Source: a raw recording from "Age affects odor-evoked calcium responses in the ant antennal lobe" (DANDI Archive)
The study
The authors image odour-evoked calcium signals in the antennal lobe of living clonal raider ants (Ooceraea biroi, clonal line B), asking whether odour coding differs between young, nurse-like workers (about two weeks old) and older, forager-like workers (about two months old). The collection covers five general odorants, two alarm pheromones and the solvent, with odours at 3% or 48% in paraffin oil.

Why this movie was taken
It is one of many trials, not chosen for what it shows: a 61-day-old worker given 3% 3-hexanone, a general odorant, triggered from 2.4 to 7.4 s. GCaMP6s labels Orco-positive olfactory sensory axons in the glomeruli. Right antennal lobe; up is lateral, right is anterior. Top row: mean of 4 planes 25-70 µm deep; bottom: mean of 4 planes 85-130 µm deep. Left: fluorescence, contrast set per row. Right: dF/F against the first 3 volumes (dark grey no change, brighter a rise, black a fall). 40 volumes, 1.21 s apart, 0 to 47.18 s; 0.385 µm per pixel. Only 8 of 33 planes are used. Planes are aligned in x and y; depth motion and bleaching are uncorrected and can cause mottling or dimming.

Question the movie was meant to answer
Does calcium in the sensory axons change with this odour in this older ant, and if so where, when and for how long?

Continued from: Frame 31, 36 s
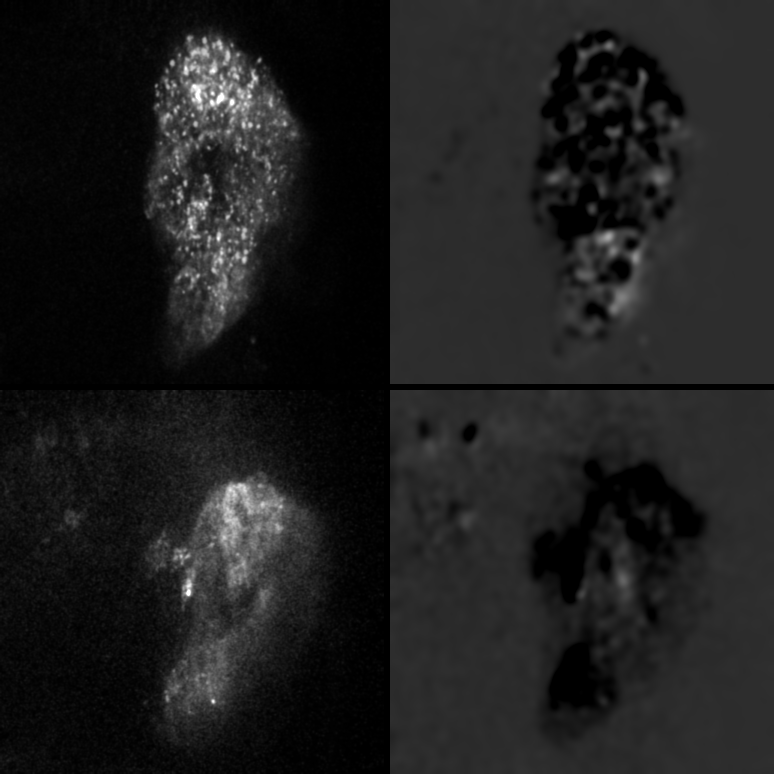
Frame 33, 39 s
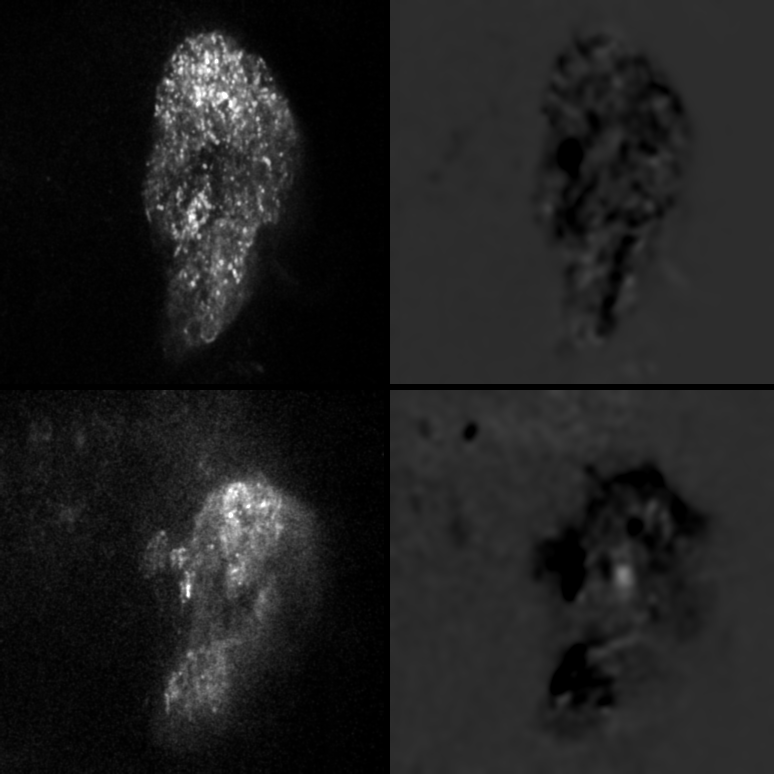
The lobe is recovering from its abrupt displacement, and the deep anterior-lateral terminals become partly readable again. Superficial mottling begins to ease by 38 s and is mild now, while the medial lobe's anterior edge flips back to dark and the faint curved structure reappears, roughly the posture of 21 and 33 s. As the dark deep lateral rim thins, the anterior-lateral focus returns only as faint streaks beside a dark spot. This supports movement as the cause of its loss at 36 s, and suggests that calcium there is now near baseline.

The streak that appeared during the lurch, in the neuropil medial to the former posterior focus, has rounded up into a compact bright body about 30% above baseline, also clear in raw fluorescence. It is not the oval, which lies about 16 µm away and stays slightly below baseline. A new odour response is unlikely about 31 s after the odour command ended. The body kept brightening as the superficial lobe recovered and did not stand out in the similar posture at 33 s, so spontaneous firing remains possible, although a depth offset left by the lurch could also explain it. The posterior bodies and much of the medial patch stay dark, so the lobe has not regained its baseline depth.

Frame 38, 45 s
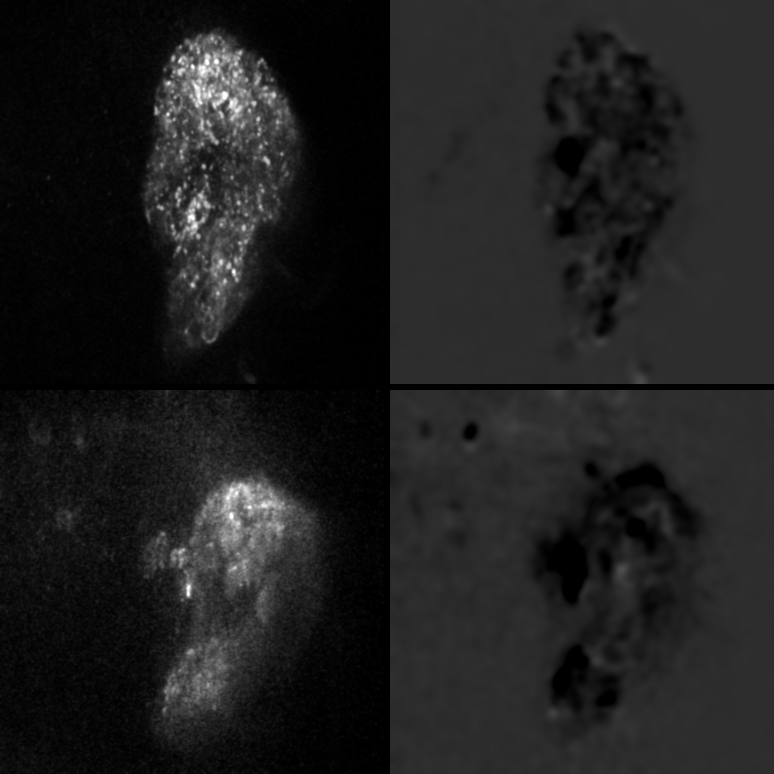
The deep terminals are now close to baseline about 37 s after the odour command ended, with no sign of a renewed odour response. The anterior-lateral focus brightened slightly at 40 s, nearly vanished by 44 s and is now a faint arc, a flicker that fits residual lobe movement better than axon firing. The oval medial to it no longer rises above baseline. The separate bright body in the central neuropil, medial to the former posterior focus, lost most of its brightness between 39 and 41 s, from about 30% to 10% above baseline, and stays a faint spot. That fall is slow enough for GCaMP6s decay, and the superficial lobe held a similar posture meanwhile, so brief spontaneous firing remains possible. However, the dark deep lateral rim also changed shape, so depth movement could explain it.

The posterior bodies still read dark although they are visible in raw fluorescence, and the superficial neuropil is mildly and unevenly dark. A lasting depth offset, perhaps with some bleaching, explains this better than inhibition. The anterior-lateral region, the oval and the weaker posterior focus thus all rose with the odour and have all returned to or below their starting level.

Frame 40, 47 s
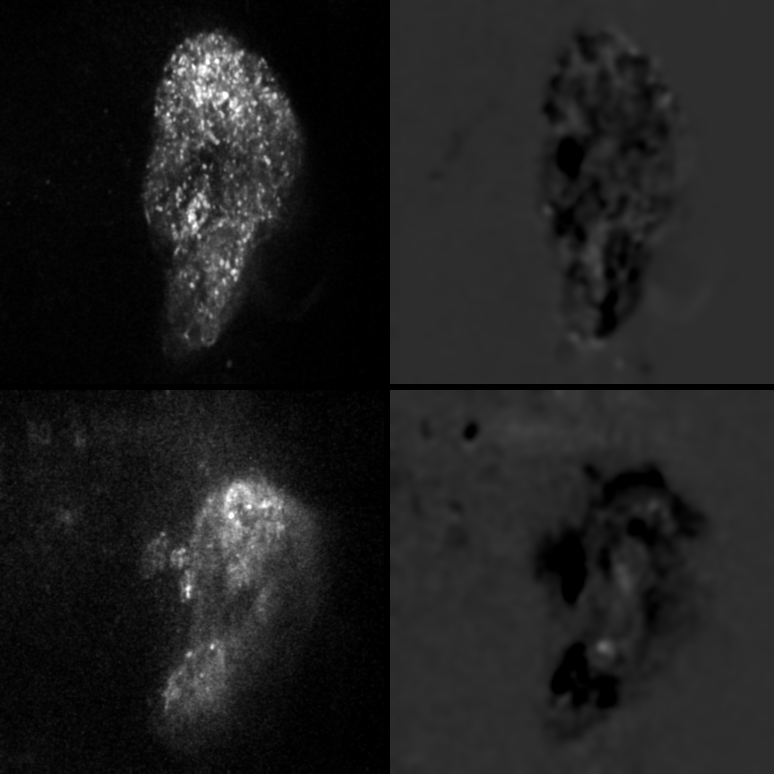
The recording ends with the deep anterior-lateral terminals near baseline, about 40 s after the odour command ended, and the lobe still moving. Their focus stays a faint patch inside the dark lateral rim, the oval medial to it is below baseline, and the spot that brightened in the central neuropil near 39 s is only a weak streak. A small bright spot at the lateral border of the deep medial neuropil was a thin streak one volume earlier. It lies against a dark patch, just as the superficial medial lobe's anterior side darkens further and the faint curved structure reappears, so displacement explains it better than new axon firing.

Overall, this trial supports a localised input response to 3-hexanone in a few deep glomerular regions. Calcium in the anterior-lateral region and the oval rose within about 2.4 s of the trigger. The first was strongest at 7-11 s and faded by roughly 28-33 s; the second peaked at 6-12 s and fell with flicker. A weaker posterior focus peaked at 8 s and ended by about 19 s. The posterior bodies never regained their resting signal, so a lasting depth offset limits any estimate of duration, and weak superficial responses could have been hidden.

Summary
In the ant antennal lobe, the axons of Orco-positive sensory neurons carry odour signals from the antenna into glomeruli. Spikes open calcium channels in their terminals, and GCaMP6s reports the calcium rise. At rest (0 s), no glomerulus stood out.

The lobe began shifting by 4 s, just after the trigger. By 5 s, two deep regions had brightened: an anterior-lateral focus and an oval medial to it. The first became a broad, smooth rise about 65% above baseline at 7 s, was still near 53% at 11 s and 38% at 16 s, fell to 10-20% at 21-27 s and was near baseline by 28-33 s. The oval reached about 50% at 6-12 s and fell over a similar period, but flickered with movement. A weaker focus posterior to the first peaked near 35% at 8 s and ended by about 19 s. A string of puncta posterior to the superficial lobe brightened about two-and-a-half-fold by 8 s and was back at rest by about 15 s.

The superficial lobe showed only mottling. The lobe lurched again near 29 and 36 s, without re-creating the early foci. A separate spot in the central neuropil, about 16 µm from the oval, brightened briefly near 39 s. The deep posterior bodies stayed dark, which fits a lasting depth offset better than inhibition.

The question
Yes, with limits on size and duration. Calcium rose in at least two, probably three, deep glomerular regions, the first within about 2.4 s of the trigger. The 7 s frame shows the coherent rise during odour, and 16 s shows it outlasting the odour command by about 8 s. A second 3-hexanone trial in this ant lit the same three sites, whereas an ethanol trial lit none as a distinct focus, even during a large lurch. Two other 61-day-old ants also showed a sustained deep anterior focus with 3-hexanone. An odour response is therefore much likelier than a movement artefact.

Uncorrected depth motion still blurs the exact size and duration. It could also hide weak superficial responses: in the second trial a posterior superficial glomerulus brightened, but ethanol gave a weaker rise there too. With eight planes, no solvent trial compared and no young ant given this odour, this says nothing about age.

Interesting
1. The anterior-lateral rise outlasted the odour command by well over 10 s, with a half-life near 8 s, longer than GCaMP6s decay alone should give. Receptor neurons may keep firing, or odour may linger. In fly receptor axons, calcium responses can also continue after sharply ended odour pulses (PMC5960692). I am fairly sure of the persistence, but not its cause. Antennal recordings with measured odour delivery would separate these.

2. The puncta outside the lobe brightened with 3-hexanone in both of this ant's trials and not with ethanol, then cleared faster than the anterior-lateral terminals. They are probably odour-driven axons or other labelled processes; their identity is a guess. Tracing them through all 33 planes would show where they lead.

3. The lobe moved soon after the trigger. This could be an odour-evoked motor reaction, but it also moved at 29 and 36 s without a new command, so coincidence is plausible. Confidence is low. Filming antennae and mouthparts during odour and solvent trials would test it.

4. A compact spot in the posterior superficial lobe darkened from 5 s and then stayed dark through every later lurch. It did not darken in this ant's second 3-hexanone trial, so a bright structure leaving the imaged depth is likelier than odour-evoked inhibition. Confidence is moderate. A calcium-insensitive marker would decide.

